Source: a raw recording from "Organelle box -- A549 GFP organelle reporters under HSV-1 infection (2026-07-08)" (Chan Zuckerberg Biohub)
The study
Live human lung adenocarcinoma cells (A549), each well carrying one GFP-tagged organelle marker, are filmed uninfected or infected with mCherry-tagged herpes simplex virus 1 at MOI 3, on a spinning-disk confocal. With this marker there are 18 control and 32 infected fields.

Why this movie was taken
It is one field of the uninfected control, for comparison with infected wells; it was not chosen for what it shows and may be uneventful. Four panels show the same field. Top left: GFP-tagged TOMM70, marking the mitochondrial outer membrane. Top right: label-free phase reconstructed from brightfield, one plane. Bottom left: the channel for the virus's mCherry, one plane; no virus was added here. Bottom right: Hoechst (DNA), one plane. Seven frames, 0 to 18 h, every 3 h, timed from virus addition to the infected wells; 0.351 µm per pixel. Cells can move, divide or detach unseen between frames. GFP is a maximum projection that may not span the cells' whole depth. Fluorescence is reduced in size, at fixed contrast with gamma 0.7; the brightest parts can saturate. Bleaching, drift and focus are uncorrected.

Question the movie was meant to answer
Without virus, what do the mitochondria, nuclei and cell shape and number do over 18 h, if anything?

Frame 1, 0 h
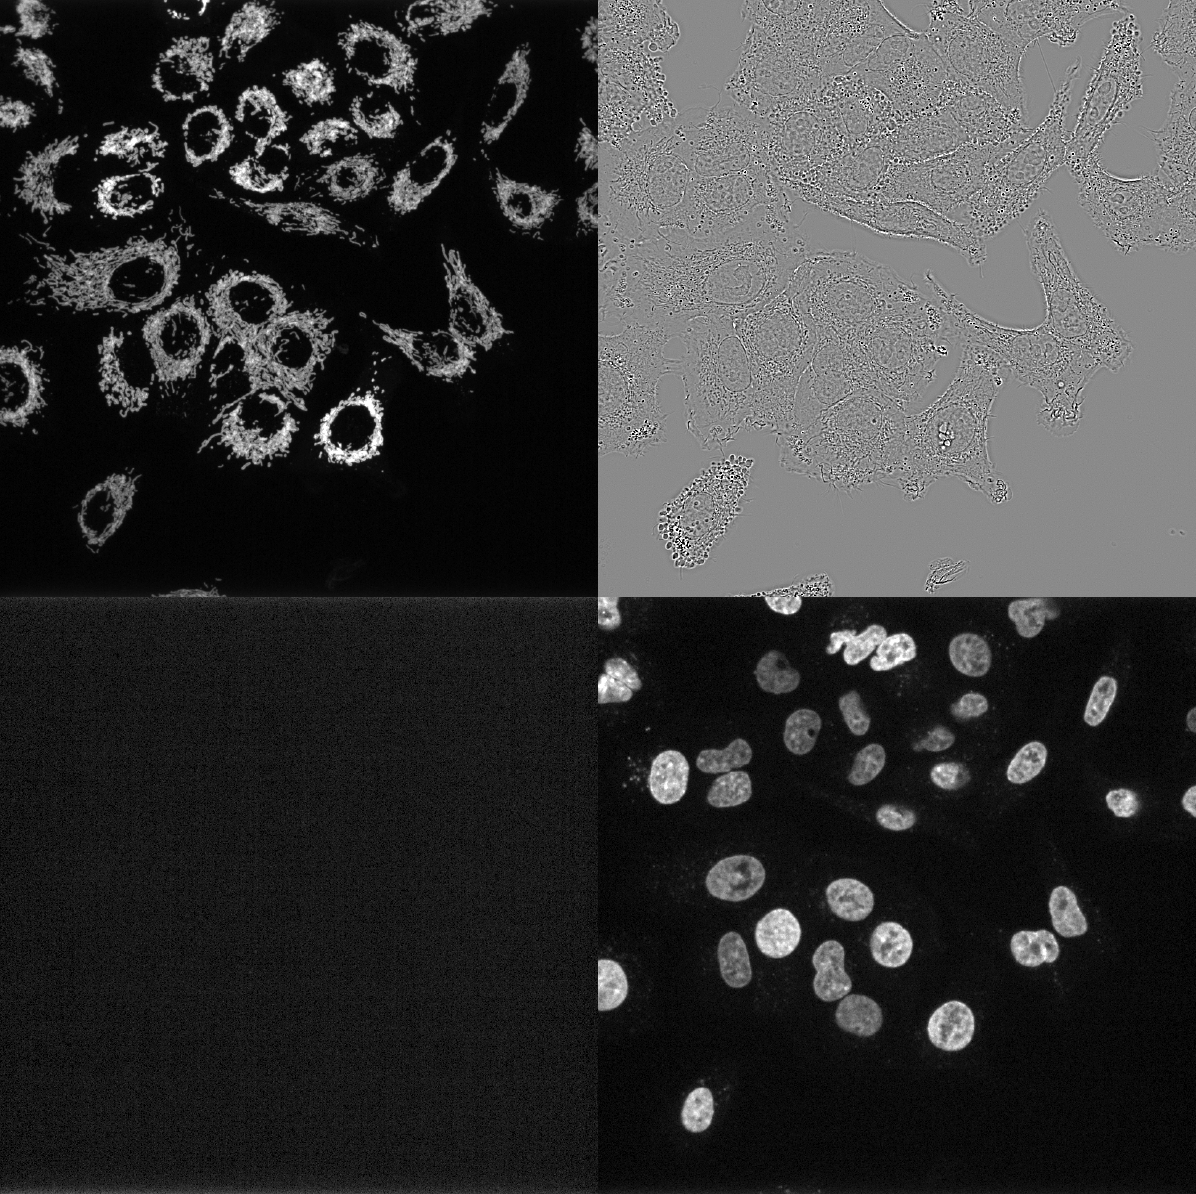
These A549 cells are lung adenocarcinoma cells of alveolar type II-like origin, which normally spread as epithelial islands, migrate and divide roughly once a day. TOMM70 is an outer-membrane receptor that receives chaperone-bound proteins for mitochondrial import, so its GFP tag outlines the organelles but does not report membrane potential or respiration. Mitochondria are carried along microtubules and continually fuse and divide, so their shape reflects that balance. This well sets the baseline for judging HSV-1's effects on mitochondria, nuclei and cell survival.

At the start the cells are attached and in interphase. They form a loose, subconfluent sheet with open substrate to spread into, and several have tapered extensions, suggesting motility. Mitochondria surround the nuclei, extending as long filaments in well-spread cells and packing into dense rings in others, including one very bright cell. That brightness probably reflects uneven tag expression or thickness rather than greater activity. About 35 nuclei, some cut by the field edge, show textured chromatin with dark gaps, some probably nucleoli; none has clear mitotic chromosomes. A few are lobed or indented, deeply so in one of two neighbours at the top, which is common in this aneuploid line. An isolated cell at the island's lower edge is full of granules, possibly lipid droplets or vesicles. The mCherry channel is empty, as expected without virus.

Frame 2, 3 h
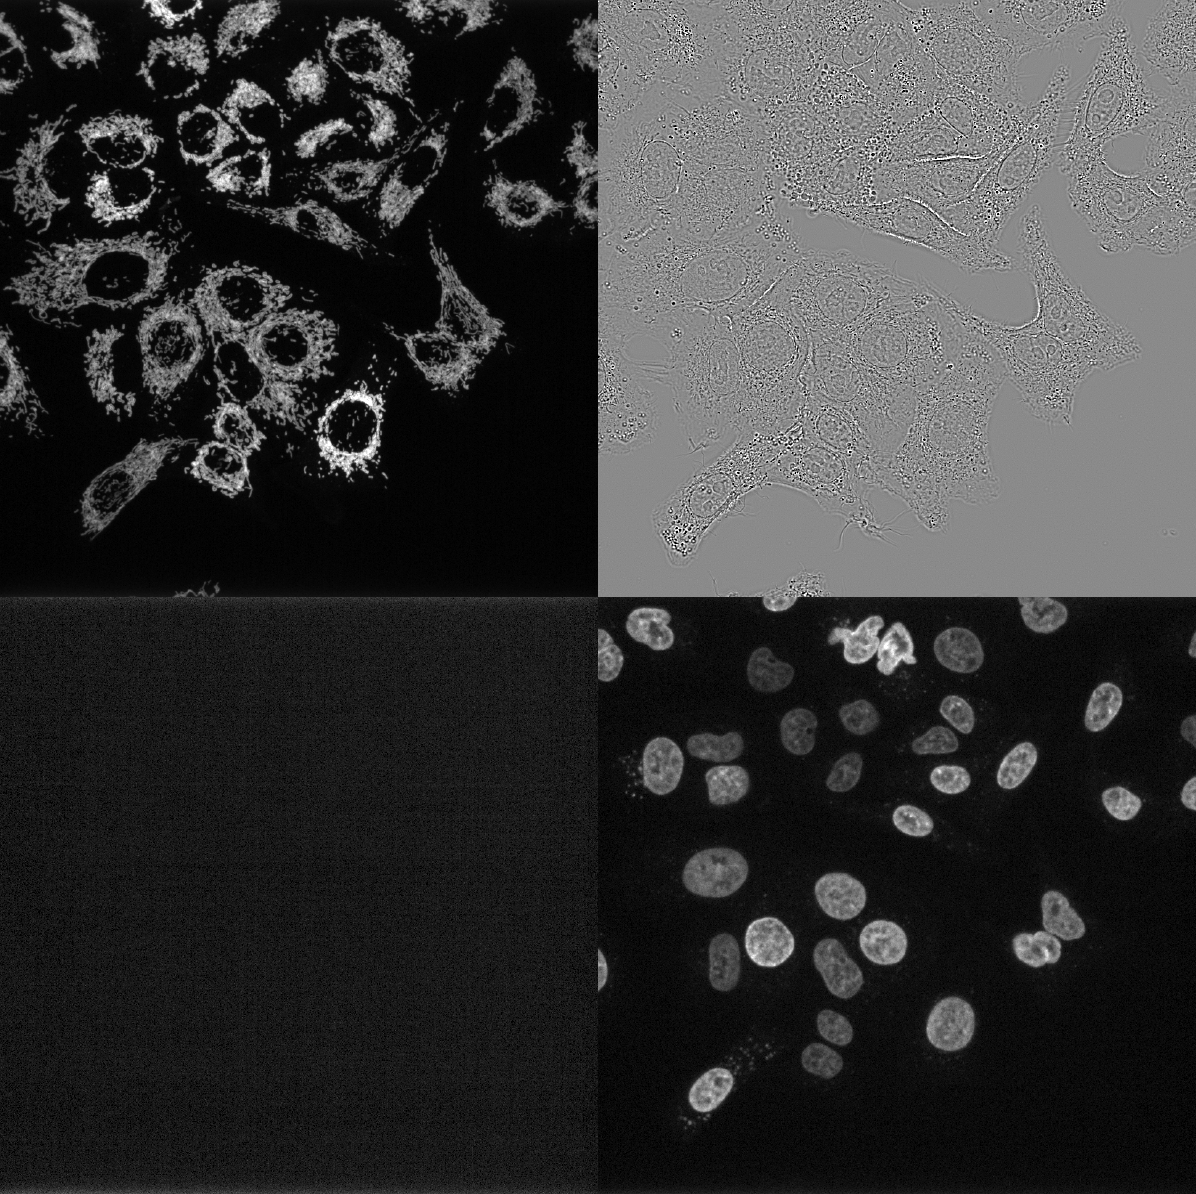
The uninfected cells keep cycling and moving. At the island's lower edge one cell has apparently divided: the single large nucleus there at 0 h is replaced by two smaller, dimmer nuclei side by side, each ringed by its own compact mitochondrial network. Mitosis itself fell between frames, but the paired, similar nuclei, already with interphase chromatin, fit recent daughters. In dividing cells generally, mitochondria fragment and are shared between daughters, then reconnect; the dense rings probably reflect daughters that have not yet fully respread.

The granule-filled isolated cell has elongated and made contact with the island. Its mitochondria now stretch along its axis, as expected if they follow microtubules, and its granules are less prominent, which argues against it having been dying. Many nuclei look somewhat broader, and some dimmer, possibly from flattening, though focus or bleaching could contribute. Of the two neighbouring nuclei at the top, one was already lobed at 0 h; its oval partner has now become pointed and folded too, without clear apoptotic fragmentation. Elsewhere mitochondria remain filamentous.

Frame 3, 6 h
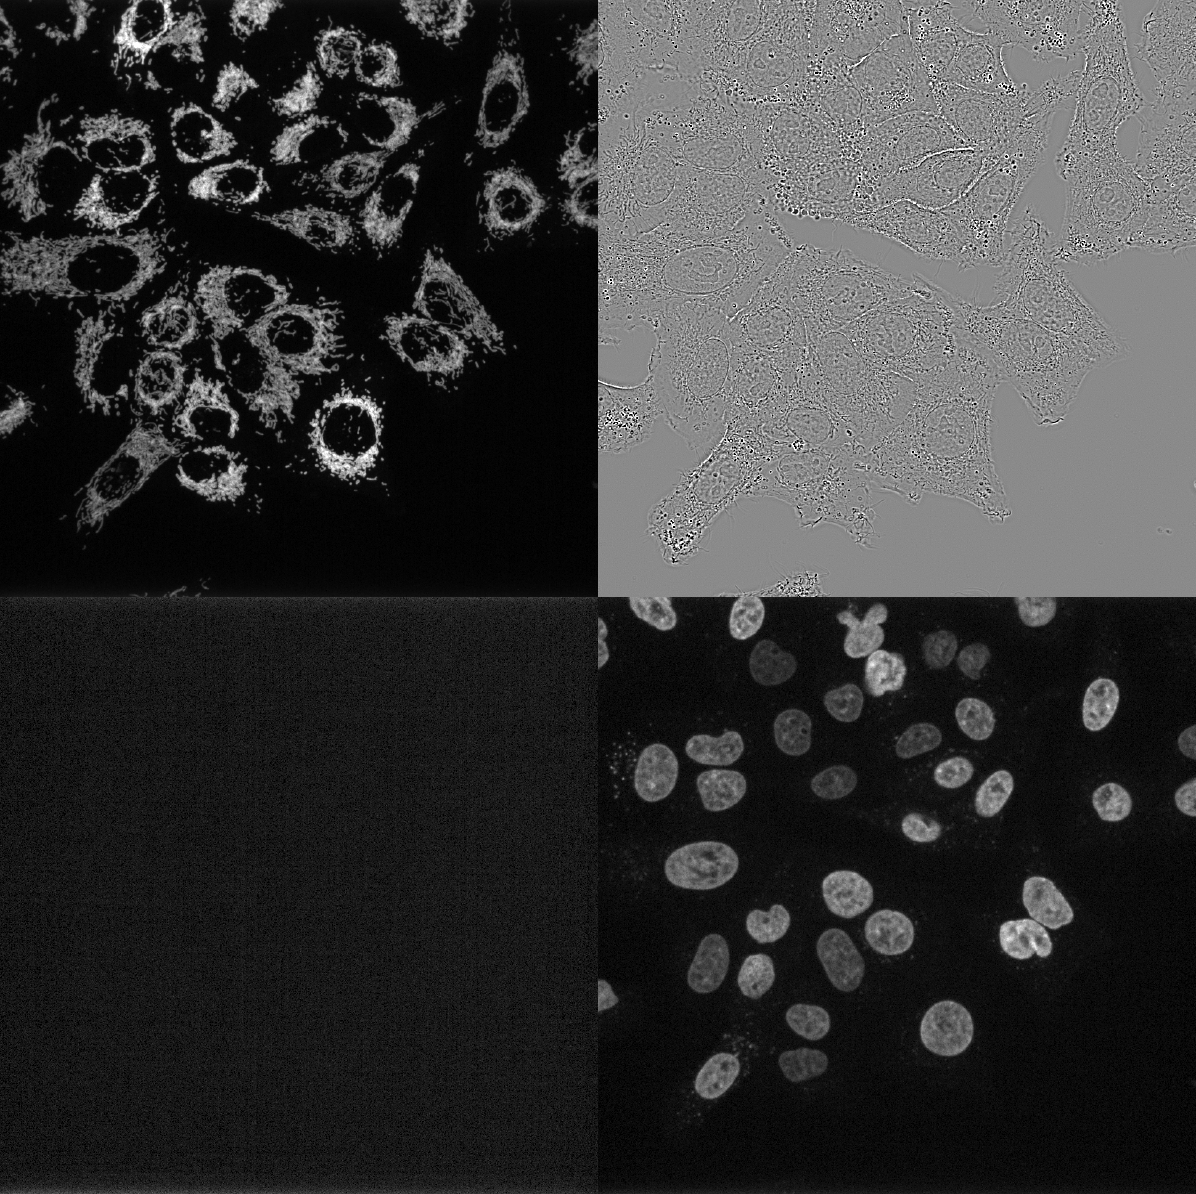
The uninfected culture is still proliferating: two more cells have apparently divided. In the lower island, the large, bright, round nucleus of 3 h has been replaced by two smaller ones, each inside its own compact mitochondrial ring. Near the top edge, a large dim nucleus has likewise given way to two small dim ones with paired mitochondrial clusters. Both pairs already have interphase chromatin, so mitosis and nuclear reassembly were completed unseen within 3 h. The large size of both parent nuclei fits replicated DNA before division, though size alone cannot show this.

The earlier daughters support the respreading idea: their nuclei have broadened and their tight mitochondrial rings have loosened into wider, asymmetric networks, probably as the cells flatten and microtubules carry mitochondria outward.

The two folded nuclei persist, one still lobed and the other rounder, without fragmenting; this favours reversible deformation or abnormal shape over apoptosis. Elsewhere mitochondria remain largely filamentous, and no cell is clearly dying.

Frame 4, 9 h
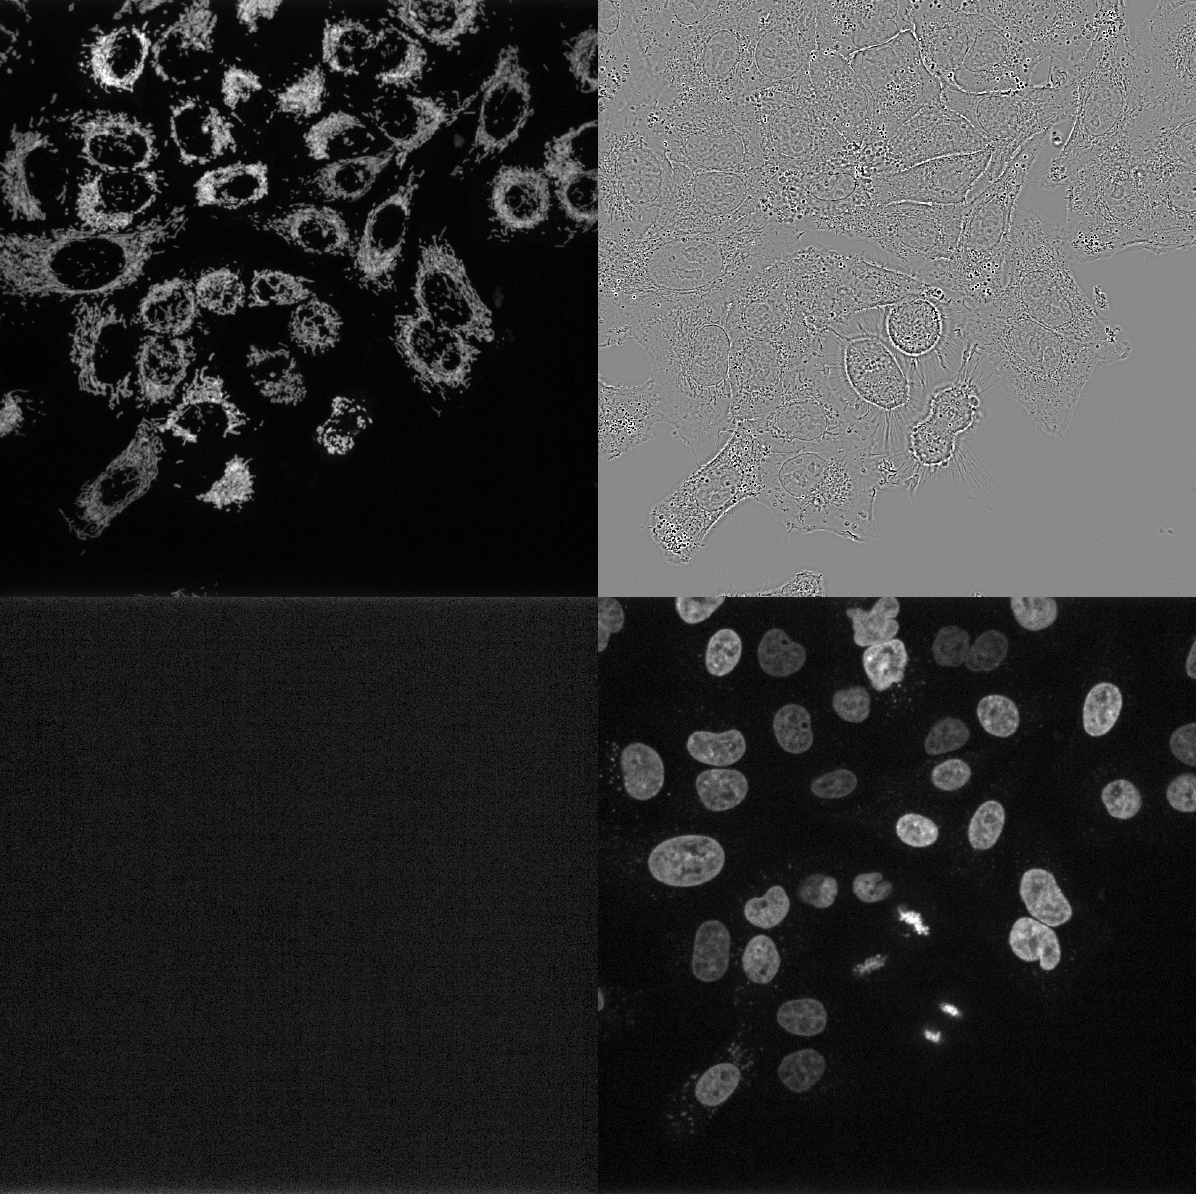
Mitosis is now caught directly in this uninfected island. Three neighbours that had large interphase nuclei at 6 h have rounded up and condensed their chromosomes: two hold metaphase-like plates, and the cell with the bright mitochondrial ring has separated its chromosomes into two masses while its waist pinches in. It is in late anaphase or telophase, so it has passed the spindle checkpoint. Thin retraction fibres still tie the rounded cells to the substrate, probably guiding later respreading. A fourth neighbour has apparently finished, leaving two small interphase nuclei with compact mitochondrial networks.

Mitochondria in the furrowing cell are short, separate pieces in both halves, so they are being shared between the daughters. Mitosis need not have cut them all: this cell's loose mitochondria were already short and bead-like in interphase at 6 h, beside neighbours with long filaments. In other mitotic cells, CDK1 activates the fission protein DRP1 (PMC11977278), which may add to this. The metaphase-like cells, which came from those filamentous neighbours, keep more tubular mitochondria, so mitochondrial shape in division partly follows the cell's earlier state.

Earlier daughters near the top have broadened further. The folded nuclei persist without fragmenting, and no death is evident.

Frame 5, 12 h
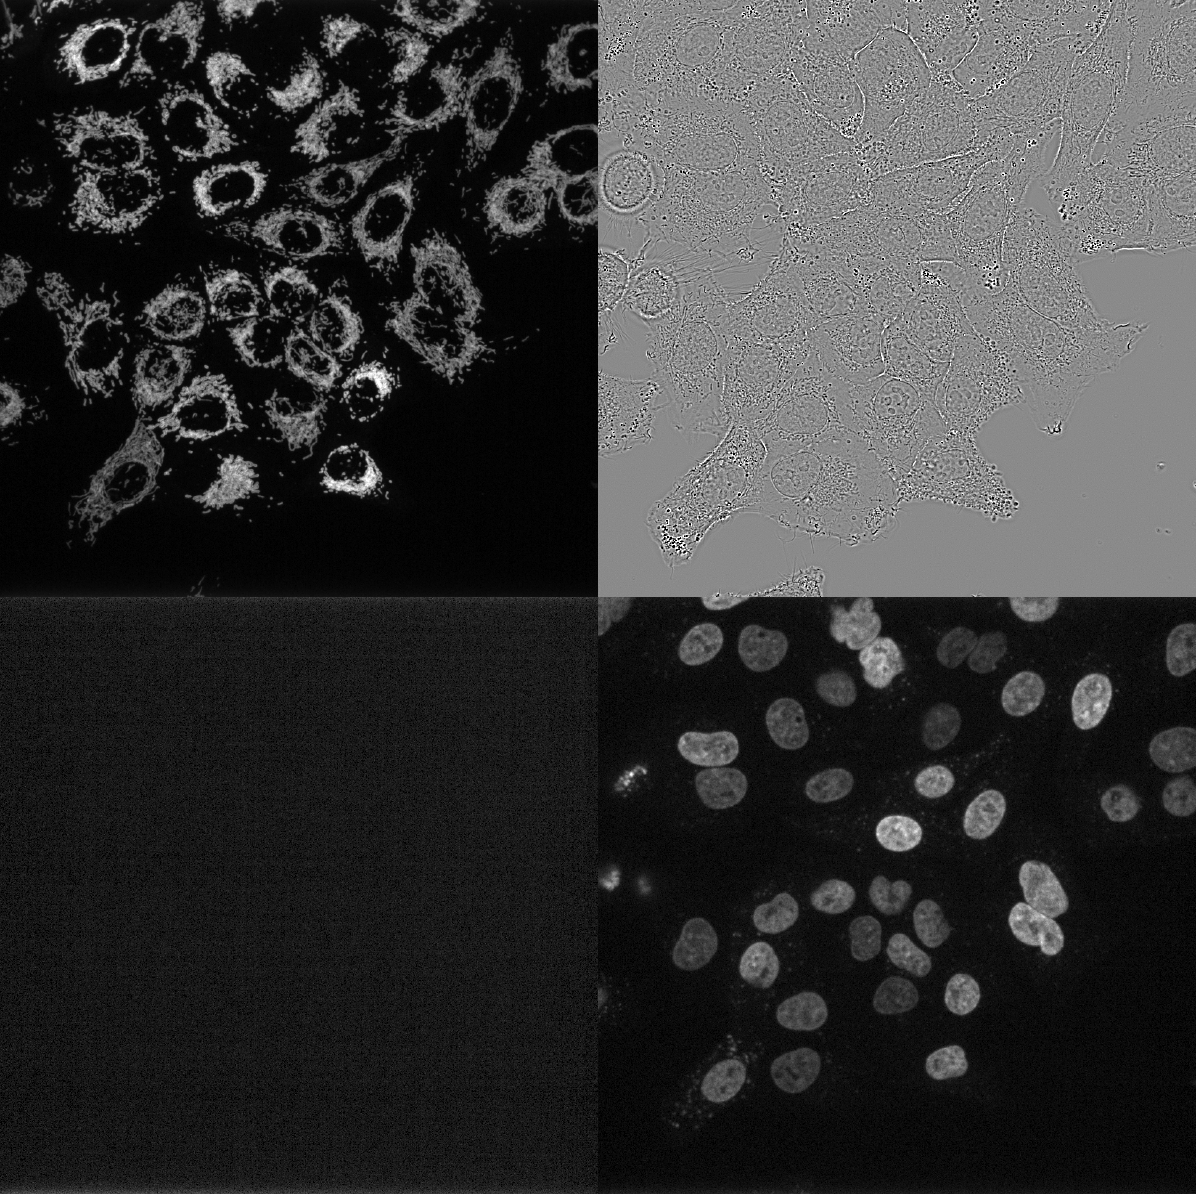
All three mitoses caught at 9 h have been completed, so the metaphase-like cells were not arrested. Six new interphase nuclei lie where the two chromosome plates and the separating pair had been, and the rounded bodies have flattened into the sheet. The furrowing cell's daughters have moved apart and put out protrusions at the open edge. Their mitochondria are dense and bright on one side of the nucleus, with short pieces around it. The short form resembles their mother's before division, so it need not mean slow recovery; the brightness probably reflects crowding and inherited tag expression. The other daughters have more tubular, perinuclear mitochondria, again like their mothers.

A second mitotic cluster has begun at the opposite side. One cell has rounded and condensed its chromosomes irregularly; its dense filaments of 9 h are now dim, sparse, mostly short mitochondria, which fits mitotic fragmentation. Below it, the very large nucleus of 9 h is replaced by two adjoining round cells with retraction fibres and compact DNA masses, probably fresh daughters, though their blurred DNA leaves the stage uncertain.

The folded nuclei persist, and no death is evident.

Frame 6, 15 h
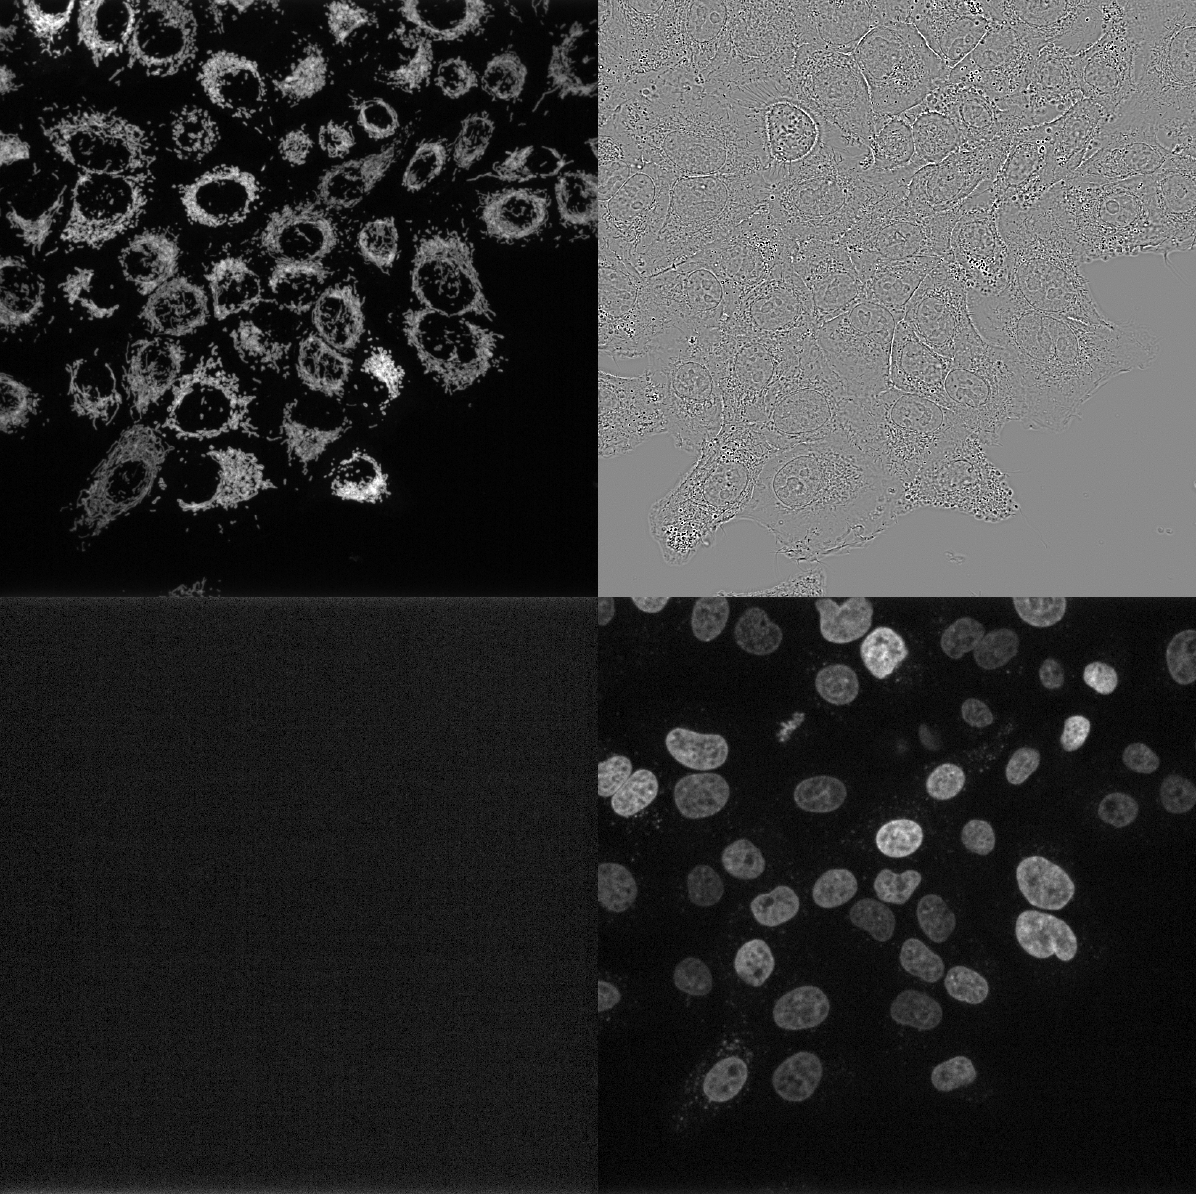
The uninfected culture goes through another burst of division. The cell that was condensing its chromosomes at 12 h has apparently divided, leaving two bright, adjoining interphase nuclei with mitochondria on their outer sides. Near the second cluster, a dim nucleus of about 225 µm² has apparently given way to two dim ones of about 150 µm², each with the thick, tubular mitochondria of the former cell. On the opposite side of the island, several large nuclei have given way to a crowd of smaller ones in compact mitochondrial rings; cells moved too much to match every pair. Two dim, small nuclei with tight mitochondrial clusters there are probably the newest daughters. Elsewhere in the sheet, another cell has rounded up with a metaphase-like plate, its mitochondria scattered as short pieces; they were already stubby at 12 h.

The bright daughters from the 9 h furrowing cell still carry dense, short mitochondria, heaped on one side of the nucleus, while other daughters have filaments. Tag expression and mitochondrial form inherited from the already bright parent may contribute.

The folded nuclei look broader and smoother, supporting reversible deformation. The island spreads further into open substrate, and no death is evident.

